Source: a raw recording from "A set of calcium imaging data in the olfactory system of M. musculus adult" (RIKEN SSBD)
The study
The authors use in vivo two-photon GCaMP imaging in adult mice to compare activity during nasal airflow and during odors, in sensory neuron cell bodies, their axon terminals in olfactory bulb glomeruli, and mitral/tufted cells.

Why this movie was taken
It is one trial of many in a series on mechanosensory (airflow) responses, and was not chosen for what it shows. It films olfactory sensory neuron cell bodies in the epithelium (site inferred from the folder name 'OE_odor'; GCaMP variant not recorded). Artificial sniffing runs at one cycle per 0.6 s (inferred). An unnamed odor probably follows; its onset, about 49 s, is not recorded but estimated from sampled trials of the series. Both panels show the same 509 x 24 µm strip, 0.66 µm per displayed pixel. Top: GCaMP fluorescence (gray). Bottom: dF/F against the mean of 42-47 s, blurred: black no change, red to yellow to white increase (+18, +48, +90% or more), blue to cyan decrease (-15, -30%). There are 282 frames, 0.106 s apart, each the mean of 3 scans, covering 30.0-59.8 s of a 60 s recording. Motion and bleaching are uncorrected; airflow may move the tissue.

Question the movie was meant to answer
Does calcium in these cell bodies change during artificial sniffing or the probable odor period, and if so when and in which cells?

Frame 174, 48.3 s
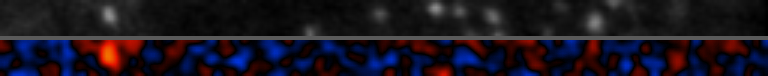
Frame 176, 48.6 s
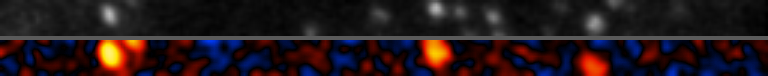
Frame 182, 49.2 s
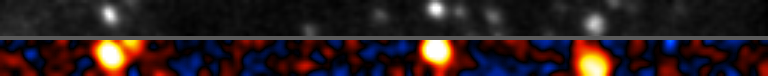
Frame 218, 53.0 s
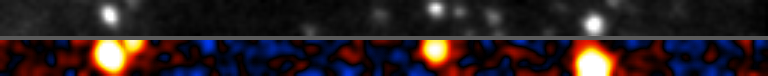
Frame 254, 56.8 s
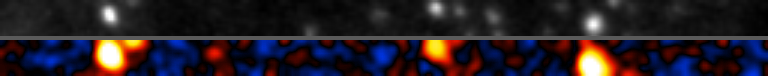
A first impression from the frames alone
Onset, peak time and persistence are uncoupled among neurons driven by one stimulus. Frames: the leftmost soma is raised first (48.3 s) and the other three are clear by 48.6 s. The mid-strip soma is at the display limit by 49.2-49.5 s, then fades steadily to orange by 58-59.8 s. The far-right soma starts weaker but by 51-52 s is among the strongest, and like the leftmost cell it is still near or beyond the display limit at the end. The faint neighbour climbs slowly yet fades about as far as the mid-strip cell. Earlier notes found the same pattern in three other trials. Established: CNG-channel adaptation and receptor affinity shape these responses. Inference: one affinity scale cannot easily give early-start/early-fade, early-start/late-fade and slow-climb/large-fade together, so cells may differ in adaptation, calcium removal or GCaMP load as well as in affinity. A common odor offset alone fits poorly, since two cells were still rising as the mid-strip soma fell.

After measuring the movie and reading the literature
Smell neurons keep their own repeatable time courses
In one strip of a mouse's nose, one of four responding smell-sensing nerve cells reached its calcium peak about two seconds before the other three in all four trials, a kind of cell-to-cell difference that is already published; the cause cannot be told from these films.

What cannot be tested comes first: no odor timing, identity or concentration is recorded, so why these cells differ stays open. What is seen is four responding neurons in one field, filmed in four trials.

The four do not share one time course, and each repeats its own closely. In 4 of 4 trials the mid-strip cell peaks first, near 49.4 s, while the other three climb until about 51.4-52.1 s. In 4 of 4 the faint neighbour of the left cell fades fastest, with an apparent constant of 8 s against about 13 s in the left and far-right cells. Differences between the mid-strip cell and the rest exceed differences between trials. Both results survive three background treatments; motion, bleaching and spill are too small to cause them.

Other parts of the claim weaken. Which cell starts first depends on the threshold, and all starts fall within one sniff. The order of the three late peaks is unstable. The left and far-right cells look unfading partly because their displayed centres clip: cores keep about 80% of peak, unclipped rims just over half. The mid-strip cell has a shorter decay constant than these two in 3 of 4 trials and a longer one in the fourth, so its low end reflects an early peak and perhaps a modestly faster fade. The far-right spot may be more than one cell. The recording stops before any decay finishes.

The reader argued that one affinity scale could not easily give this pattern. In a simple model it nearly can: with brief effective odor and slow calcium, affinity differences alone give the right order of peaks, and cell-specific decay brings held-out error near trial noise. If odor lasted beyond 50.5 s, affinity alone fails, and adaptation in the mid-strip cell plus cell-specific decay predicts held-out trials best, by a small margin. The clustered late peaks hint at a common offset, which would favour adaptation. I rate the two accounts about equal.

The phenomenon itself is in print. Zak and colleagues imaged olfactory neuron cell bodies in living mice and stated that kinetics in a field are highly diverse and each cell's waveform remarkably stable across trials (PMC7335155). Receptor-dependent adaptation is reported in Drosophila (PMC3499765). The source paper could not be read, though the file name suggests it plots this trial. What is left is a clean example of a known behaviour; valve timing, several concentrations and unclipped data would be needed to go further.

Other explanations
1. M adapts or enters depolarization block during longer odor. For: lowest held-out error; the other three peaks cluster at 51.4-52.1 s, as a common offset would give. Against: adaptation without cell-specific decay does worse held-out (0.042) than affinity alone (0.036); no stimulus record. About 0.45.
2. Cell-specific calcium removal or GCaMP load alone. For: N decays fastest in 4 of 4 at dF/F similar to L; one affinity with free decay gives 0.038. Against: places M's peak at 49.9 s instead of 49.4 s. About 0.05 as sole cause; likely a contributor for N.
3. Display clipping. Shown to exaggerate persistence of L and R; M's early peak survives in unclipped rims.
4. GCaMP saturation in L and R. Not excluded; N's similar dF/F with faster decay argues against it as a full account.
5. Motion, bleaching, spill from L to N. Measured as too small.
6. R is two overlapping cells: response centroid 2.5-3.5 px below the resting one, late/peak 0.47-0.49 in the top half, 0.61 in the bottom. Not excluded.
7. Local airflow or mucus delivery. Could delay R by about 0.2 s; delays alone barely improved an early fit (0.0501 against 0.0515).
8. Averaging and excerpting: 3-scan means (0.106 s) and sniff averaging blur onsets and cannot create a 2 s peak difference; the end at 59.8 s truncates every decay, so decay constants are apparent values from under one time constant.

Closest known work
Nearest: PMC7335155 (Zak et al. 2020), opened in part. Same: in vivo two-photon imaging of mouse OSN somata; it states that calcium response kinetics across OSNs in a field are "highly diverse" and that the waveform of individual cells is "remarkably stable across trials of the same odor when respiration is stabilized" (its Supplementary Fig. 1, not viewed). That is the confirmed core here. Differs: freely breathing mice, known odors; the passages read assign no cause to kinetics. Left as new: only this worked example under artificial sniffing.

PMC3499765 (Getahun et al. 2012), opened in part: kinetics and adaptation depend on receptor; differs in being Drosophila spike recordings across receptor families.

PMC8270923 (Xenopus), opened in part: ORN somata differ in sensitivity and spontaneous rate; no comparable decay analysis in passages read.

PMC8085013 (Olfr73 in mouse OSNs), opened in part: dynamics of one receptor; no comparison between neighbouring cells in passages read.

PMC3240484, abstract only: cites odor- and glomerulus-specific durations, rise times and latencies of ORN input.

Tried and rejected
Motion, bleaching, background choice and spill as causes. Sniff-locked calcium in the tail as evidence of continuing odor: the ripple shares the phase of non-responders. Unsmoothed fits, dominated by that ripple, were replaced by sniff-averaged fits and held-out fits with 14 starts. Core pixels clip. My first draft said M does not decay faster than L or R; a check shows a shorter constant in 3 of 4 trials, so that was withdrawn. Model parameters are not measurements: several sit at bounds and stimulus shape was free. Held-out trials are the same cells and stimulus, so they test noise fitting, not mechanism.

